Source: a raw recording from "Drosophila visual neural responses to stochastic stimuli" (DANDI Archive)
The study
The authors alter ion channel expression in single cell types of the Drosophila motion-detection circuit and ask how the timing of excitatory and inhibitory inputs sets the speed tuning of motion detection. The direction-selective T4 cells (light edges) receive excitation from Mi1 and Tm3 and inhibition from Mi4 and CT1.

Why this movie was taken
The collection records neural responses during visual stimulation. Here a living female fly carries RNAi against the calcium channel cacophony in Tm3, and Tm3 neurons in the optic lobe express the voltage indicator ArcLight (grey, dims slightly on depolarisation). One panel, 930 nm excitation. The session used visual stimuli, but what was shown in this clip is not stored. The clip lasts 59.69 s (195 frames, 4 raw frames averaged in each, about 0.31 s apart), assuming 13 Hz; the file's series header says 3 Hz, taken to be an error. Frames appear already motion-corrected, which can leave black margins and jumps; 1 px smoothing, fixed contrast, no bleaching correction. Scale not recorded; orientation may be rotated or mirrored. Voltage signals may be too small to see; horizontal stripes or uniform flicker are probably stray stimulus light.

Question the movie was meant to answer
How does the ArcLight signal of Tm3 neurons with cacophony RNAi behave over time during a visual-stimulus session?

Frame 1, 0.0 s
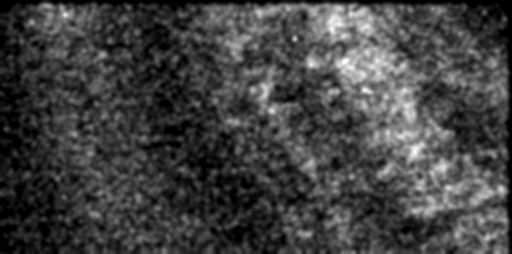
Tm3 neurons carry ON signals through the fly's motion circuit. In other work, light increments make L1 release less glutamate, which relieves inhibition of Tm3 and depolarises it. Tm3 dendrites sample several neighbouring columns in the outer medulla, and their axons contact T4 dendrites in the innermost medulla layer (M10) before continuing to the lobula. There, Tm3 and Mi1 excitation meets inhibition from Mi4 and CT1, and their relative timing helps set T4's speed tuning.

Cacophony is the fly's CaV2-type channel. It is best known for driving transmitter release, but calcium current can also shape the membrane potential, so its knockdown could change the size or time course of Tm3's response as well as its output. ArcLight reports the voltage side of this, dimming when Tm3 depolarises.

At this moment labelled Tm3 membrane is densest in a broad oblique band, with a weaker, patchy strand alongside it and dim tissue beyond. This fits layered arbors of many overlapping columnar neurons, probably in medulla neuropil, though the layers cannot be assigned with confidence. Single cells do not stand out, and the fine grain is mostly photon noise. Brightness here reflects how much membrane and indicator is present, so one frame cannot reveal whether Tm3 is at rest or responding.

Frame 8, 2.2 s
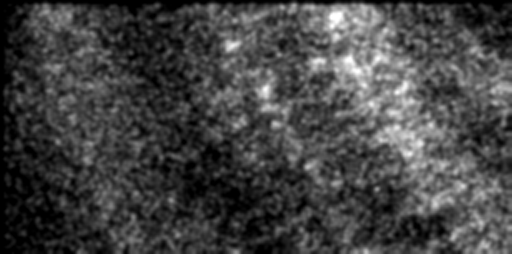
Tm3 membrane brightens slightly during these two seconds. Between the first 0.6 s and 1.2 to 2.2 s the dense band gains about 3% and the weaker strand about 6%, the direction ArcLight would report if cells across both levels repolarised or hyperpolarised together. It is a single small rise against frame-to-frame noise of about 2.5% in the band, so it cannot yet be called a response.

Neither level dims as a shared depolarisation would make it do. Tm3 responses are graded, and ArcLight typically changes by only a few percent. Each frame averages about 0.3 s, so brief depolarisations would be diluted, and columns responding at different times would partly cancel. None of this says anything yet about the cacophony knockdown.

The repeated views do clarify anatomy: several bright spots along the weaker strand return at nearly the same places, so they are structure rather than photon noise. They are probably swellings or local clusters of Tm3 arbor, perhaps repeating with the columns, though single cells still cannot be traced.

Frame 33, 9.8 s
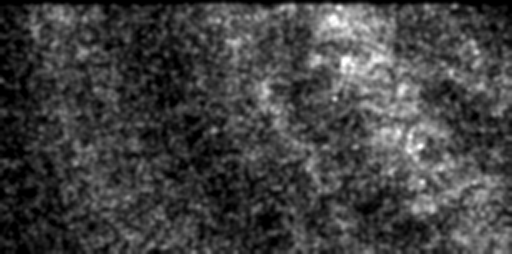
Tm3 dims across its labelled levels after about 6 s, the change ArcLight reports for depolarisation. From 2.2 to 5.9 s the dense band and the beaded strand stay bright. From 6.4 to 9.8 s both average 4 to 5% lower, while unlabelled tissue shows no matching step. A drop this small is hidden by the grain of single frames and appears only when a whole level is averaged. It is probably a depolarisation shared by many columns, although one step could also come from a small change of focus.

One cluster in the band looks brighter at 4.6 s, when the arbor as a whole is still bright, and weaker again by 6.2 s; alone it cannot be read as a response. At 9.8 s several beads look faint, but each is within about one standard deviation of its own average. Their flicker is no larger than elsewhere in tissue of the same brightness, so it is mostly photon noise.

The beads' repeated return supports their being fixed parts of the Tm3 arbor. A control fly would be needed to judge the effect of cacophony knockdown.

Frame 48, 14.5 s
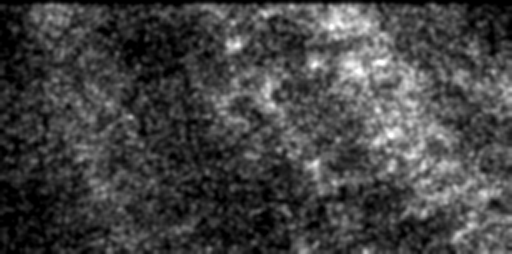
Tm3 brightens again after about 11 s, as ArcLight would if the cells repolarised. The dense band averages about 3% higher from 11.4 to 14.5 s than from 9.8 to 11.0 s. The strand changes the same way, by less than its noise can confirm. The dim state that began near 6 s therefore lasted roughly 5 s before lifting, which fits a sustained, reversible depolarisation better than bleaching. The beads that looked faint at 9.8 s are distinct at 14.5 s, though single beads are too noisy to follow voltage. No dimming travels along the band to suggest columns being depolarised in sequence.

The labelled tissue is layered: beyond the dark gap next to the beaded strand, a faint, broad band persists. Averaged over these seconds, thin processes cross the gaps between the levels, so the levels are linked by neurites. In other work Tm3 arborises in medulla layers M1, M5 and M9/10 (PMC6845231) and again in the lobula. Three linked levels fit the medulla set, which would make the strand M5, but which end is M1 remains a guess.

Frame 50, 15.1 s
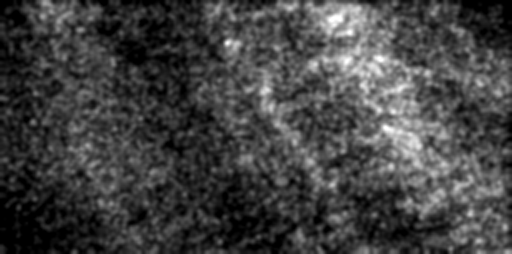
Tm3 shows no readable voltage response in this 0.6 s. The beads of the thin strand fade at 14.8 s, and by 15.1 s part of the strand is distinct again, while the dense band stays bright but its brightest patches rearrange. A depolarisation dims ArcLight by only a few percent, so texture changes this large and patchy are more likely photon noise plus small brain movements. The blank margin at the edge of the view also shrinks by 15.1 s, which suggests the motion correction was adjusting for such a shift.

When the strand returns, its beads are joined by a narrow line of label, so it is probably a thin, continuous sheet of Tm3 arbor cut edge-on, with neighbouring columns' processes abutting at one depth. Calling it simply beaded may have overstated the gaps. Its thinness makes it especially sensitive to focal shifts, whereas the broad band would be a safer place to measure voltage.

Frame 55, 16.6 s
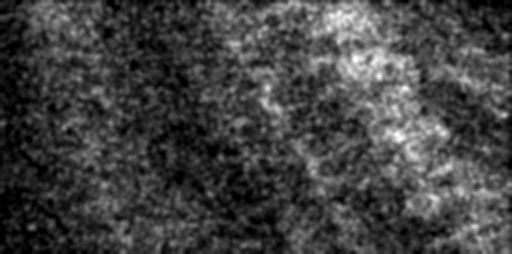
Tm3 begins to dim again at about 16 s, some 10 s after the first drop. The dense band is about 5% lower at 16.3 to 16.6 s than at 14.8 to 15.9 s, and the strand falls about 3%. Two frames alone would be weak evidence, but the change has the same direction and size as the drop near 6 s. Both levels move together, as they would if many columns depolarised at once. A repeat after 10 s suggests a slow periodic stimulus, though what the fly saw is not stored. The bright streak within the band at 15.1 s lasts one frame and is probably noise.

Beyond the far side of the dense band, past a narrow dark gap, a fainter strip recurs and is most distinct at 16.3 to 16.6 s. Averaged over the frames so far it is made of fine parallel lines rather than a mesh, so it is probably a bundle of Tm3 neurites entering or leaving the neuropil, not another arbor level.

The thin strand looks broken at 16.6 s, but a gap in one noisy frame does not show a gap in the arbor.

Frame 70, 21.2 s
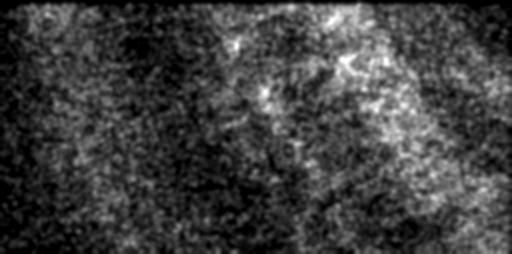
Tm3 stays dim from 16.3 to 18.2 s and then recovers, which completes a second episode like the one near 6 s. The dense band and the strand average about 4% lower during the dip than from 19.0 to 21.2 s. A blank margin appears at 17.2 s as motion correction shifts the image, but the remaining sideways shifts are small and do not follow the brightness, so lateral movement is a poor explanation. A focal shift that recurred with the stimulus is harder to rule out. A shared depolarisation is now the likelier reading. The dip is deepest for about 2 s and then eases; in other work Tm3 answers light-on flashes with a transient response (PMC6845231).

An angular bright patch in the upper band recurs at 20.3 and 21.2 s and is probably a dense piece of arbor, its outline shaped by photon noise.

The thin strand's upper and lower beads are joined by a narrow line of label at 17.2 s and again at 20.3 s. This strengthens the case for a continuous, thin level of Tm3 processes with local swellings.

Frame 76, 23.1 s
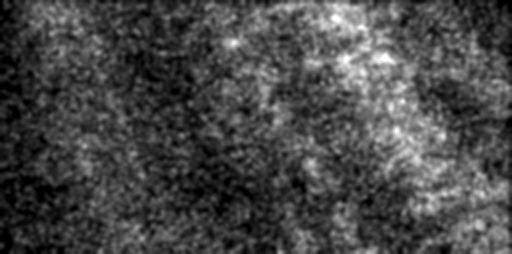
Tm3 shows no voltage change in these 1.9 seconds that rises above the flicker. The dense band stays brighter than its neighbours throughout, without the run of dimmer frames expected if many columns were depolarised together.

The angular patch in the upper band breaks up by 21.5 s, so its shape was probably mostly noise. Bright spots do recur at about that level at 21.8, 22.8 and 23.1 s, so some densely labelled Tm3 arbor probably lies there. Their quick changes are too large and irregular to read as alternating hyperpolarisation and depolarisation.

Along the thin strand, the second bead is clear until 22.8 s but weak at 23.1 s, while the uppermost bead and a lower one stand out. Neighbouring parts of one arbor level could differ in voltage if their columns saw different light. However, the blank margin is gone by 22.8 s, marking a shift in image alignment, so slight movement combined with noise is the simpler explanation.

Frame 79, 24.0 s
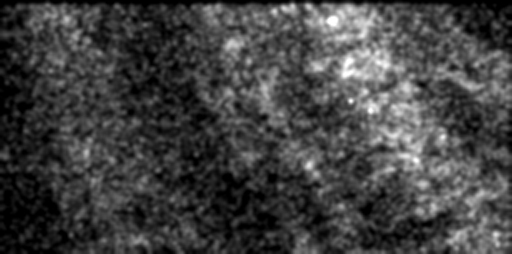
Tm3 shows no voltage change over this 0.9 s that lasts beyond a frame or two. The dense band stays brightest and its patches rearrange, with no clear shared dimming to suggest that many columns depolarised together. The thin strand's second bead is clear at 23.4 and 23.7 s and softer again at 24.0 s, while a lower bead nearly vanishes at 23.7 s and then returns. Such out-of-step flicker could in principle come from columns seeing different light, but it is no larger than photon noise gives in tissue this dim.

The new detail is in the faint strip beyond the dense band. A narrow line of label marks its inner edge at 23.4 s, weakens at 23.7 s and returns at nearly the same place at 24.0 s. It lies along one of the brightest of the parallel lines that make up the strip, so it is real Tm3 membrane, probably a neurite or a few running together at the bundle's edge. This supports the strip being a tract rather than an arbor level.

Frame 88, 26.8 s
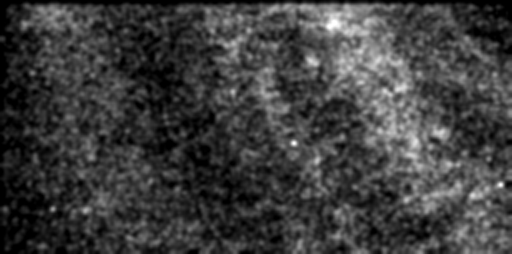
Tm3 dims abruptly at about 26.3 s, the third such drop at 10 s spacing after those near 6 and 16 s. The dense band averages 8% lower and the strand 6% lower at 26.5 to 26.8 s than from 24 to 26 s. Both levels fall together, as they would if Tm3 depolarised across many columns. The regular timing points to the visual stimulus, probably a slow alternation of light and dark in which the dim part follows light-on, but that is inferred from the cells and not from a stimulus record.

The band's upper patch blurs into its surroundings at 26.8 s. The whole arbor is near its dimmest then, so the loss of contrast partly reflects the shared drop, and a small focal shift may add to it.

A compact spot near the band's upper end persists. A smaller spot in the darker gap between band and strand is clear at 24.9, 25.2 and 26.8 s. It holds its place in the average of the movie so far, where thin processes also cross the gap, so it is probably a swelling on a neurite linking the arbor levels. The beads' out-of-step flicker continues and is mostly photon noise.

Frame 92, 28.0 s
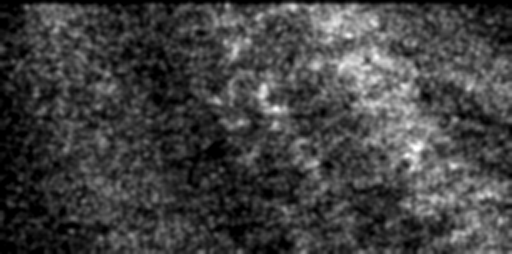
Tm3 starts to recover within about a second of its drop. The dense band is about 5% below its average from 26.5 to 27.1 s and about 2% below it from 27.4 to 28.0 s, and the strand follows. A sharp fall with a partial return fits a depolarisation that peaks and then settles to a smaller level, as in a transient light-on response. The upper patch of the band is distinct again by 27.1 s and remains so through 28.0 s.

Several details of the arbor gain support. A compact site low in the band is bright at nearly the same place from 27.4 to 28.0 s, so it is probably densely packed Tm3 membrane. The spot in the gap between band and strand recurs, and at 27.4 to 27.7 s label extends from it toward the upper patch, which favours a short linking process.

The strand's second bead resolves into an angled pair of spots at 28.0 s. The ring of faint label beside it is clear in one frame, but the average of earlier seconds shows the same faint arc around a dark centre. It is probably Tm3 arbor surrounding unlabelled tissue, perhaps within one column.

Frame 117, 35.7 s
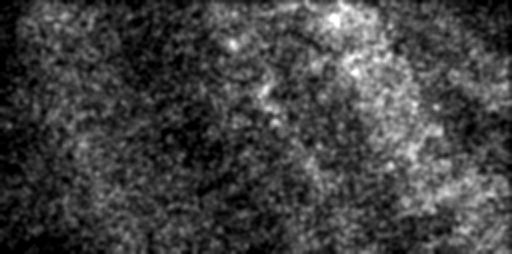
Tm3 stays dim until about 31 s and then brightens again, closing a dim episode of roughly 5 s. The dense band averages nearly 4% higher from 31.3 to 35.7 s than from 28 to 31 s, and the strand about 2% higher. About 5 s bright and 5 s dim would suit alternating 5 s dark and light flashes, a stimulus used on Tm3 in other work (PMC6845231), with the dim half as the depolarised, lit half. The stimulus is not stored, so this stays a guess.

The compact site low in the band, bright at 28.0 s, loses its outline by 30.5 s, and a patch near the same level brightens at 33.2 s. Averaged over this interval the site is still there, so it is a fixed, dense piece of arbor that photon noise hides in single frames. The ring beside the strand also survives averaging as a faint arc around a dark centre.

The strand's second bead shows an angled shape again at 32.0 and 35.7 s, probably a bend or neighbouring swellings of Tm3 arbor. At 30.5 s label runs from it down to the lower bead, further support for a continuous thin level.

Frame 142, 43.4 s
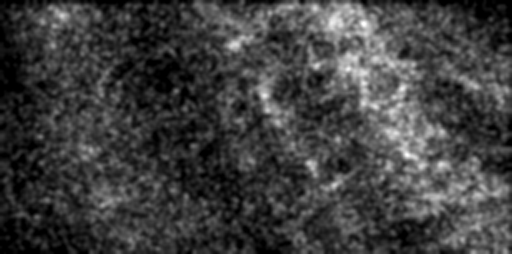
Tm3 dims again at about 36 s, the fourth drop of the 10 s series. The dense band averages about 6% lower at 36.3 to 37.2 s than at 34.5 to 35.9 s, and the strand falls as much, so the softer look at 36.9 s is a shared loss of brightness. Both recover by 2 to 3% from 38 s, which is why the band's upper spot looks distinct again, but remain about 2% below average to 41.4 s. This fits a peak of depolarisation followed by a weaker plateau. The later recovery is small and uncertain. Bleaching cannot cause a drop that reverses.

The thin strand's second bead persists while its outline varies, and by 42.2 s it lengthens along the strand. The uppermost and lower beads look faint around 40.9 s, while the arbor as a whole is still dim, and are clear at 43.4 s; photon noise adds to both changes.

At 43.4 s a narrow line reappears along the inner edge of the faint strip, much as at 24.0 s, as a fixed neurite in that bundle would. A short oblique line near the lower bead and a ring within the band appear only now, so neither can yet be called a neurite or a columnar outline.

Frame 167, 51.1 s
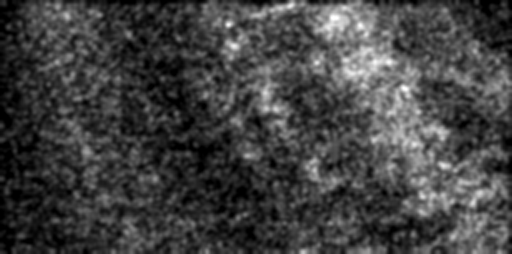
Tm3 dims a fifth time at about 46.3 s, again 10 s after the last drop. The dense band averages about 6% lower and the strand about 7% lower from 46.5 to 47.7 s than from 43.7 to 46 s. Both return close to their average by 48.4 to 51.1 s. Five drops in step with one clock are hard to explain by noise or chance movement, so the arbor is very probably following the stimulus. The quick return again suggests a response that is strongest at its start.

The dense band's two upper patches stay brighter than their surroundings throughout, which fits a high local density of Tm3 membrane.

The ring within the band and the oblique line by the lower bead are both gone by 44.6 s, so neither gains support as structure. In contrast, label joins the strand's second and lower beads at 44.6 s, again favouring one thin arbor level. The lower bead weakens at 45.8 s, just before the shared drop, and one bead is too noisy to read as voltage.

The spot in the gap recurs, with label reaching toward the upper patch at 44.6 s, supporting a process that links the levels. The bright line between strand and band at 51.1 s is too new to call a neurite.

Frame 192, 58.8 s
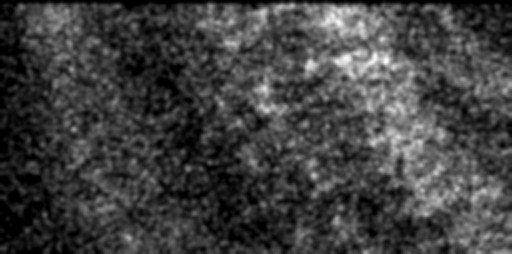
Tm3 passes through another bright phase and dims for the sixth time at about 56.8 s. The dense band and the strand average about 2% above their mean from 51.5 to 56.5 s, then fall by about 6% and remain low at 58.8 s. The softness low in the band at 57.5 to 58.8 s belongs to this shared dimming, the direction of depolarisation. A blank margin shows the image shifting at 58.8 s, but the drop begins nearly 2 s earlier.

The thin strand gives clear anatomy. Its angled second bead recurs throughout, and a narrow line of label joins it to the lower bead at 53.5, 56.3 and 57.5 s, favouring one thin Tm3 arbor level. The gap spot is distinct again at 58.8 s. The line I doubted at 51.1 s partly returns at 53.5 s; thin processes cross that gap in the average of the movie, so it is probably one of them.

Over nearly a minute, then, the labelled arbors stay put while their brightness falls near 6, 16, 26, 36, 46 and 57 s. Tm3 probably still follows a 10 s stimulus despite cacophony RNAi. Whether the size or timing is altered cannot be judged without a control.

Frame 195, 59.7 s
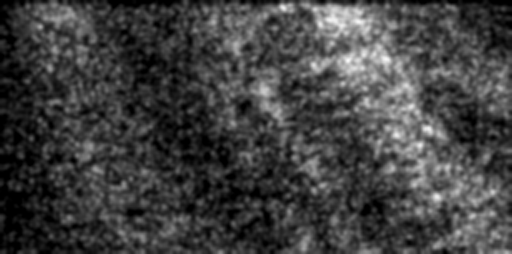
Tm3 remains dim in the clip's final 0.9 s. The dense band and the strand are still about 2% below their averages from 59.1 to 59.7 s, against about 3% just before, so the clip ends inside the dim, probably depolarised, phase. The bright cluster low in the band at 59.1 s and the spots at 59.7 s do not mark a recovery, because that part of the band as a whole stays below its average. They are probably fixed dense arbor emerging from the photon noise.

The thin strand's second bead is joined to the lower bead by a fine, nearly unbroken line at 59.1 s. The line is interrupted at 59.4 s, and the lower bead is blurred by 59.7 s. This fits a thin, continuous level of Tm3 arbor seen through noise. The gap spot weakens at 59.1 s, and at 59.7 s label spans from it to the band's upper patch, further support for a linking process.

Whether cacophony knockdown alters Tm3's graded responses remains open, since the stimulus record and a control fly are missing here.

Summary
In other work, Tm3 neurons depolarise to light increments and carry that signal from the outer medulla to T4 dendrites in layer M10, where Tm3 and Mi1 excitation meets inhibition from Mi4 and CT1. Cacophony knockdown could alter both Tm3's transmitter output and its voltage response; ArcLight reports only the voltage, dimming on depolarisation.

Over 59.7 s the labelled Tm3 arbors kept the same layered arrangement: a dense band, a thin beaded strand and a broad dim band, linked by thin processes, with a faint strip of parallel fibres beyond the dense band. Their brightness was not steady. Averaged over each level, the dense band and the strand fell together by about 4 to 6% near 6, 16, 26, 36, 46 and 57 s, and recovered between drops. The cycle is 10 s, about half bright and half dim, usually with the deepest dimming in the first 2 s of the dim half. Single frames hide it because small patches vary by about 10% from photon noise.

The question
The movie answers the question in part. Tm3's ArcLight signal rises and falls every 10 s in all the labelled levels, in proportion to how much label is present, and not detectably in unlabelled tissue. Added stray light would not do this. The remaining sideways image shifts do not follow the cycle, though a stimulus-locked change of focus is not fully excluded. Two other flies of the same genotype show the same 10 s cycle. The likeliest cause is a periodic stimulus, perhaps alternating 5 s light and dark as used on Tm3 elsewhere (PMC6845231), with Tm3 depolarised in the dim half; the stimulus is not stored, so this is inferred. There is no steady bleaching: the bright phase at 51 to 56 s matches that at 11 to 16 s.

Tm3 therefore probably still responds with cacophony RNAi. Whether the response is smaller, larger or slower than normal is not answered, because no fly without RNAi is available; the slowpoke RNAi flies also vary at 10 s but move too much to compare. The percentages include unlabelled background, so the change in ArcLight itself is somewhat larger.

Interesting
First, the dim phase often starts with a sharp dip that partly recovers within about 2 s, clearest after 26, 36 and 46 s. This could be a transient light-on depolarisation settling to a plateau. Confidence is moderate; stimulus timing, control flies and faster imaging would test whether cacophony shapes this decay.

Second, thin processes cross the gaps between three label levels, and a spot in one gap stays fixed. These are probably Tm3 neurites linking M1, M5 and M9/10 arbors. I am confident of the processes and fairly confident of the levels, but not of which end is M1. A neuropil counterstain would settle it. The beads on the strand are also fixed and could repeat with columns; a column marker would test this.

Third, the faint strip beyond the dense band consists of parallel fibres, with a bright line at its edge seen at 23.4, 24.0 and 43.4 s. It is probably a tract, either of cell-body fibres or of axons heading for the chiasm. It dims with the same cycle, so it may offer a recording of voltage in Tm3 neurites outside the arbor. Tracing the fibres in a z-stack would identify them.

